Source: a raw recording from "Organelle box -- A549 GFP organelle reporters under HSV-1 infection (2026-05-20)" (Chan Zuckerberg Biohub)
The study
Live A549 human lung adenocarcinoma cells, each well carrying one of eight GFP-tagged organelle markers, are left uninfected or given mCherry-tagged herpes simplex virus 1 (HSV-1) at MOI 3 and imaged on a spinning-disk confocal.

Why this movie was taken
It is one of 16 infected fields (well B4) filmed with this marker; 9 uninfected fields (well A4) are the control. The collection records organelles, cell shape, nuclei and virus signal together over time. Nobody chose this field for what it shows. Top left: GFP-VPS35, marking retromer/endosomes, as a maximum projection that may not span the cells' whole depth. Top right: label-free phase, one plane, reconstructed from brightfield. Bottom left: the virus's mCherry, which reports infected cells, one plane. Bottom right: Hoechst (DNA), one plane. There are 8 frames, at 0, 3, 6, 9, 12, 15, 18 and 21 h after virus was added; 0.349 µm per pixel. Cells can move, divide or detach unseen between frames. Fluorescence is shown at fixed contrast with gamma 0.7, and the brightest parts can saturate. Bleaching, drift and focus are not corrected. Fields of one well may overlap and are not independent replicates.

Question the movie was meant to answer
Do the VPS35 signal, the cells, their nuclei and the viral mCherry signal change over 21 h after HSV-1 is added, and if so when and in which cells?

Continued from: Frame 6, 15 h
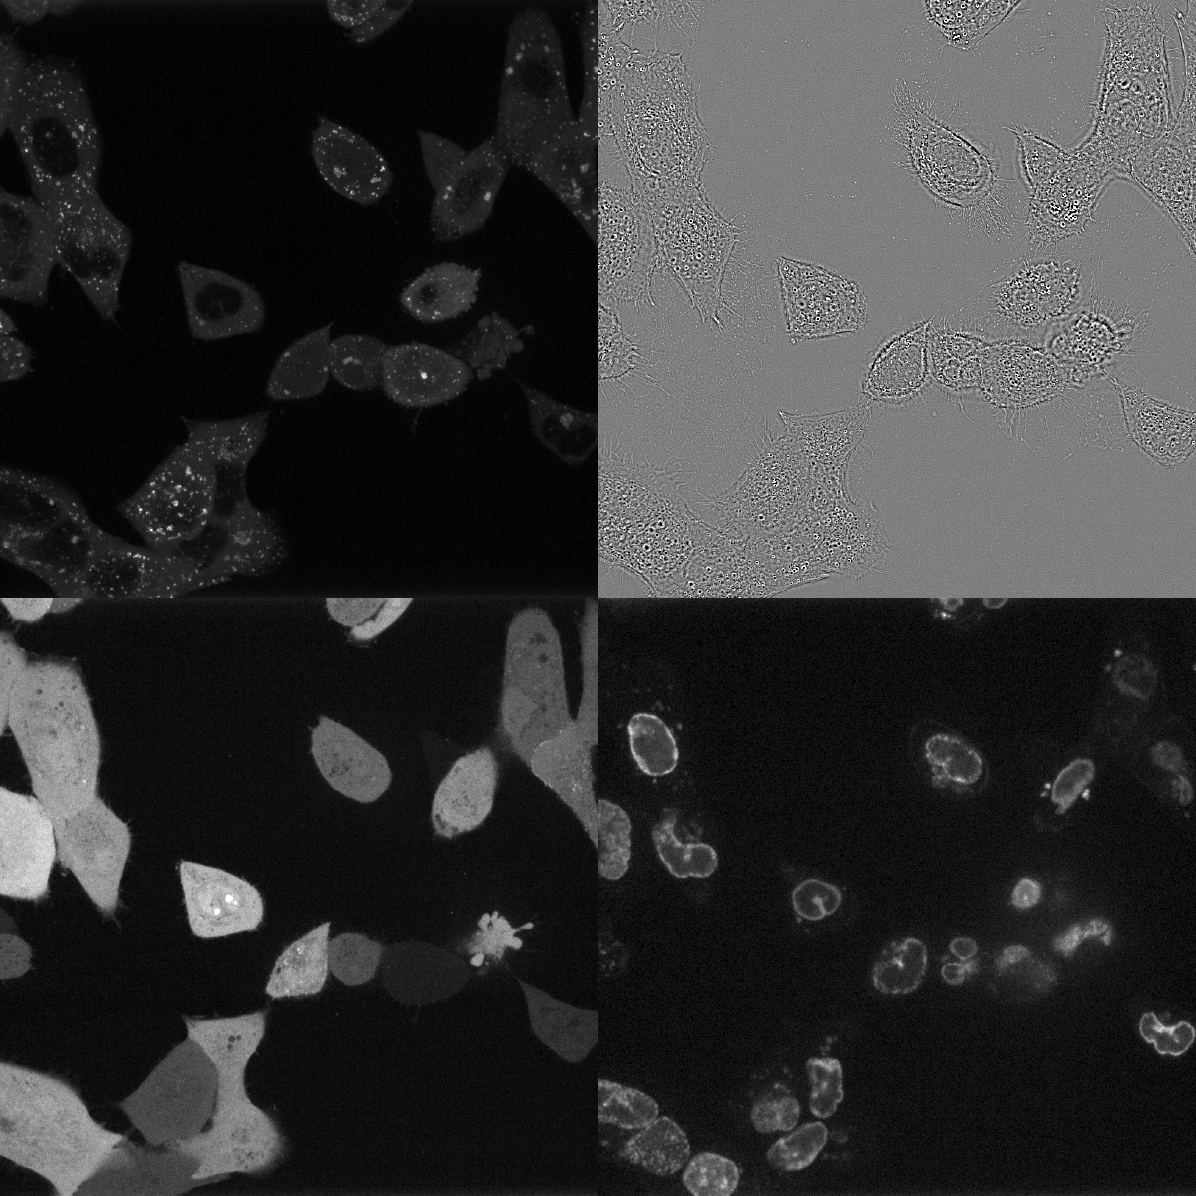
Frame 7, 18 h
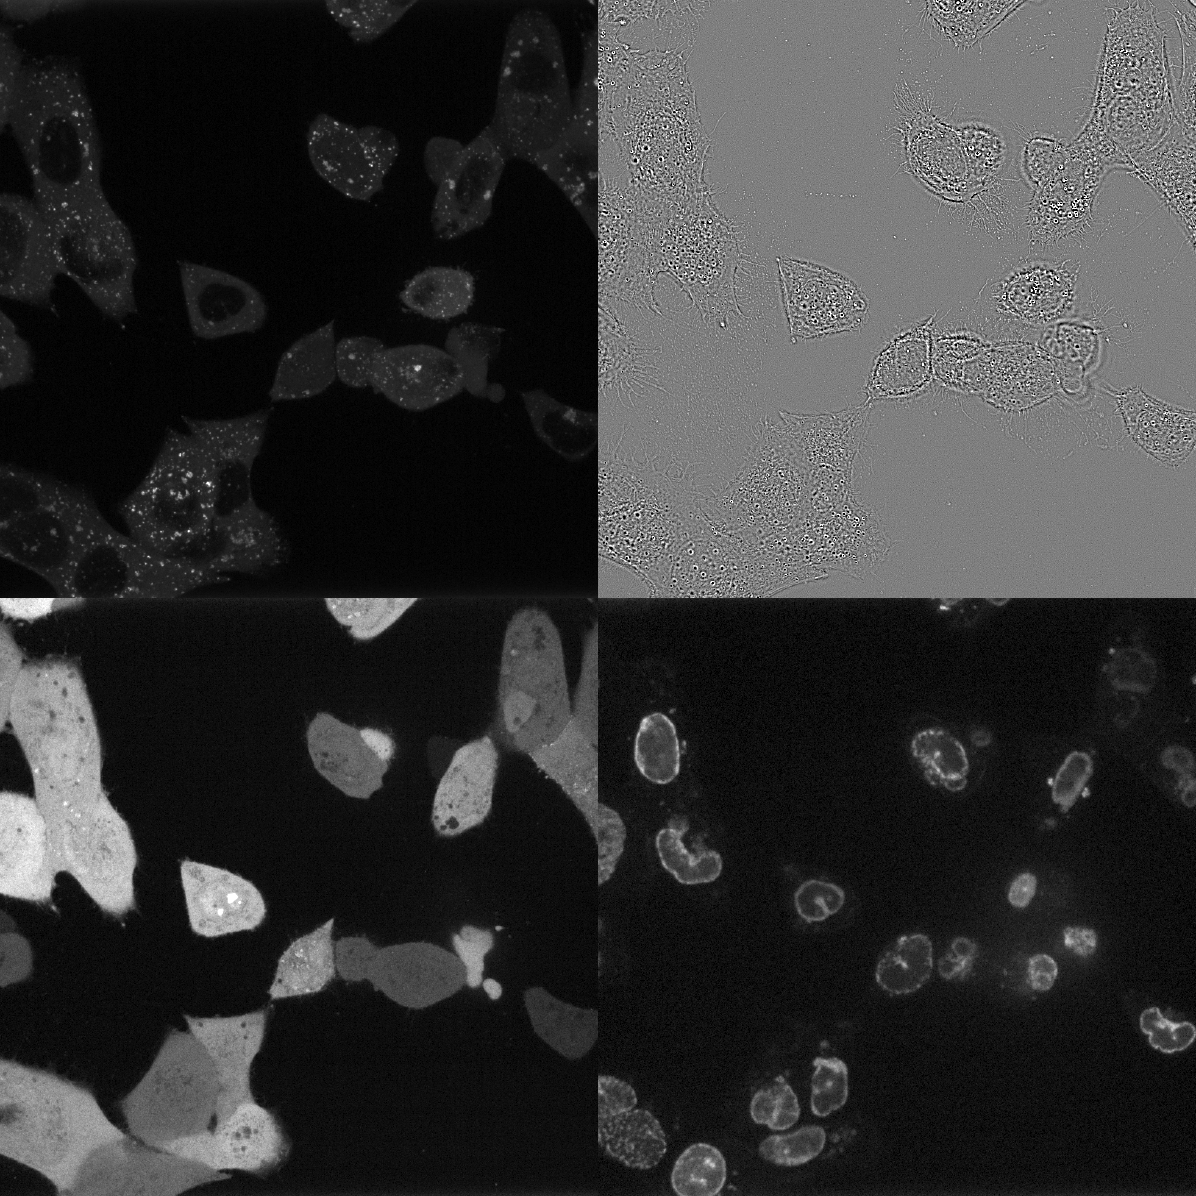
Late cells are catching up so fast that neighbours' viral protein levels meet or cross. In the right group, the large cell has risen about fourfold in mCherry to match the small round cell, which has held steady; together they show almost no mCherry border. Transfer from the small cell would have drained it, so the large cell's own expression is the simpler reading. In the upper-left pair the lower cell, dimmer at 12 h and level at 15 h, has passed its neighbour. The column and lower-right cells, matched at 15 h, have separated again as the latter brightened. A vanished border therefore need not mean fusion, which HSV-1 can cause in some strains and cell types but which is not shown here.

The blebbing cell has become a few smooth, mCherry-retaining lobes with compact, clumped DNA, so its death has progressed without complete leakage. A rounded body over twice as bright now sits against the lone upper cell. It has its own small ring of DNA and VPS35 puncta, so it is probably a small infected cell or nucleated fragment that settled there. A sharply bounded brighter body with a faint DNA ring also lies within the tall upper-right cell's outline, probably a small cell overlapping or enclosed by it.

VPS35 remains punctate in the richly punctate cell, whose nucleus is beginning to rim. The cell above the right-group pair still lacks clear mCherry.

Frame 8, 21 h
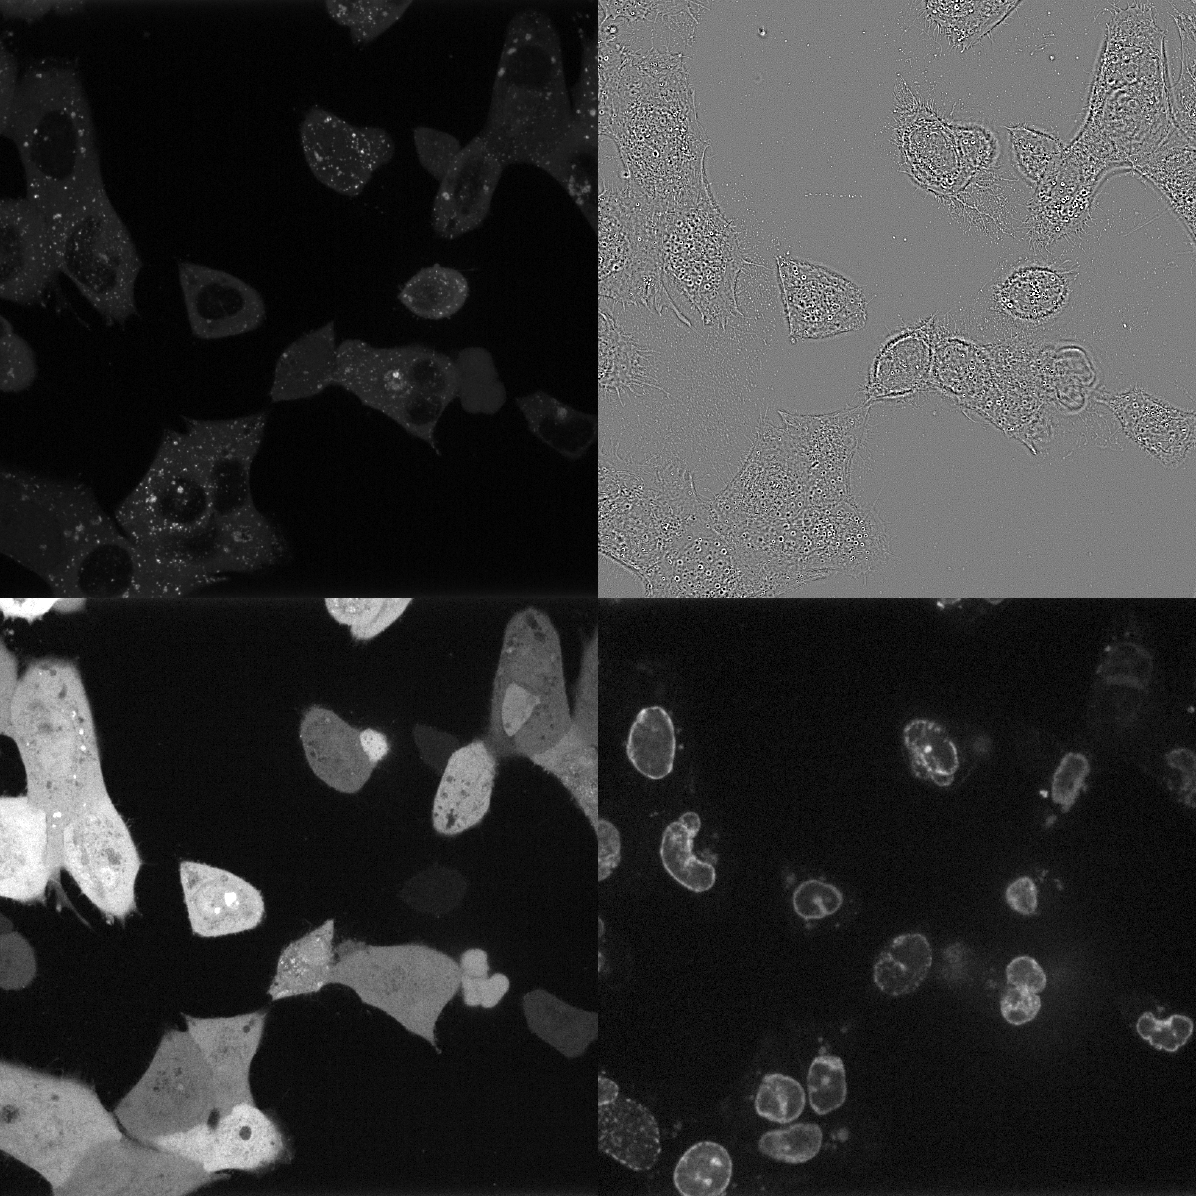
The latest cell is now entering clear viral expression while many earlier ones keep accumulating viral protein. The punctate cell above the right-group pair, only marginally above background at 18 h, is faintly mCherry-positive; slow primary infection or spread from neighbours could explain this.

The richly punctate cell's mCherry has risen slightly and its nucleus is now more clearly rimmed, supporting delayed chromatin displacement. Its VPS35 puncta are almost as dense as three hours ago, whereas bright puncta in the upper-left cell have thinned by about half. Retromer therefore still disperses at different rates in infected neighbours.

Neighbouring cells keep separate viral levels: the upper-left pair shows a distinct mCherry boundary because the lower cell has continued to climb. In the right group the large cell has spread and nearly doubled its mCherry, while a dim lobe at the small cell's previous level remains where that cell lay, so the large cell has probably spread beneath or over it. The large cell's two adjacent nuclear profiles may be lobes of one nucleus.

The dead cell has rounded into smooth, mCherry-retaining lobes whose DNA is no longer resolved in this plane. The isolated cell still keeps its rim and nuclear foci, so advanced infection has not meant prompt collapse.

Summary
Retromer normally sorts cargo from endosomes, and GFP-VPS35 began on many puncta in spread, adherent A549 cells with textured nuclei. Cells began contracting by 3 h, and the sheet collapsed between 3 and 6 h, before most cells showed much viral mCherry. Two cells had a faint mCherry haze at 3 h and led at 6 h; most followed by 12 h, and one became only faintly positive at 21 h. This spread in timing fits uneven primary infection, with secondary spread possible in the latest cells.

Chromatin became a peripheral rim, first in the isolated cell (suggested at 3 h, clear at 6 h), then in many later cells as mCherry rose. HSV-1 replication compartments are known to displace chromatin this way (PMC6832731). VPS35 became mostly diffuse in some cells, but clustered or stayed punctate in others. One infected cell blebbed at 15 h and had rounded into lobes by 21 h, whereas the brighter isolated cell survived. Some neighbours' mCherry borders vanished as a later cell caught up and returned when it overtook; fusion is not shown.

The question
Yes, all four change. Viral mCherry is barely detectable at 3 h, clear by 6 h, spreads by 9–12 h and keeps rising in many cells to 21 h, at very different times in neighbours; uninfected fields stay at background. Cell cover falls from 61% to 34% by 6 h and 29% by 21 h, and two other infected fields shrink similarly, while three uninfected fields spread and fill. Some infected cells later respread. Nuclear rims are clear in the isolated cell at 6 h, common by 12 h, and delayed in the richly punctate lower cell until 18–21 h; uninfected nuclei mostly stay filled.

Bright VPS35 puncta per cell area fall by 62–75% over 21 h in three infected fields, against about 9–18% in three uninfected ones. Bleaching alone therefore does not explain the loss, though dimming, taller contracted cells and focus may contribute. In individual cells the loss follows mCherry poorly. The infected and control fields come from one well each, so the contrast supports an infection effect without replicating it, and does not identify the viral step.

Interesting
1. The isolated cell builds mCherry foci inside its chromatin rim, tiny at 6 h and large by 21 h. They may be viral protein assemblies or capsid-rich sites. I am confident of their growth, not their identity. Identify the tagged protein, then co-stain ICP8 and capsid protein, with and without a viral polymerase inhibitor.

2. Round, mCherry-excluding spaces appear in several infected cells, visible by 12 h in the elongated right-hand cell and prominent at 21 h. They could be swollen endosomes, other vacuoles or lipid droplets. I am confident of the exclusion, unsure of the cause. Test with Rab5, LAMP1 and lipid dyes in z-stacks, plus VPS35 knockdown. Extra VPS35 lowered HSV-1 yield in another study (PMC8066283), so these GFP-VPS35 cells also need an untagged control.

3. Contraction precedes detectable reporter in most cells and is nearly synchronous, unlike mCherry. An early viral product, or something in the inoculum, could cause it. I am confident of the order, not the cause. Compare UV-inactivated virus and virus-free inoculum, with frames every few minutes.

4. Death does not follow mCherry level: the polygonal cell collapses at 15 h while brighter cells persist. Differences in apoptosis suppression or cell state could explain this; one death makes it tentative. Track many cells with caspase and membrane-integrity reporters, with and without caspase inhibition.

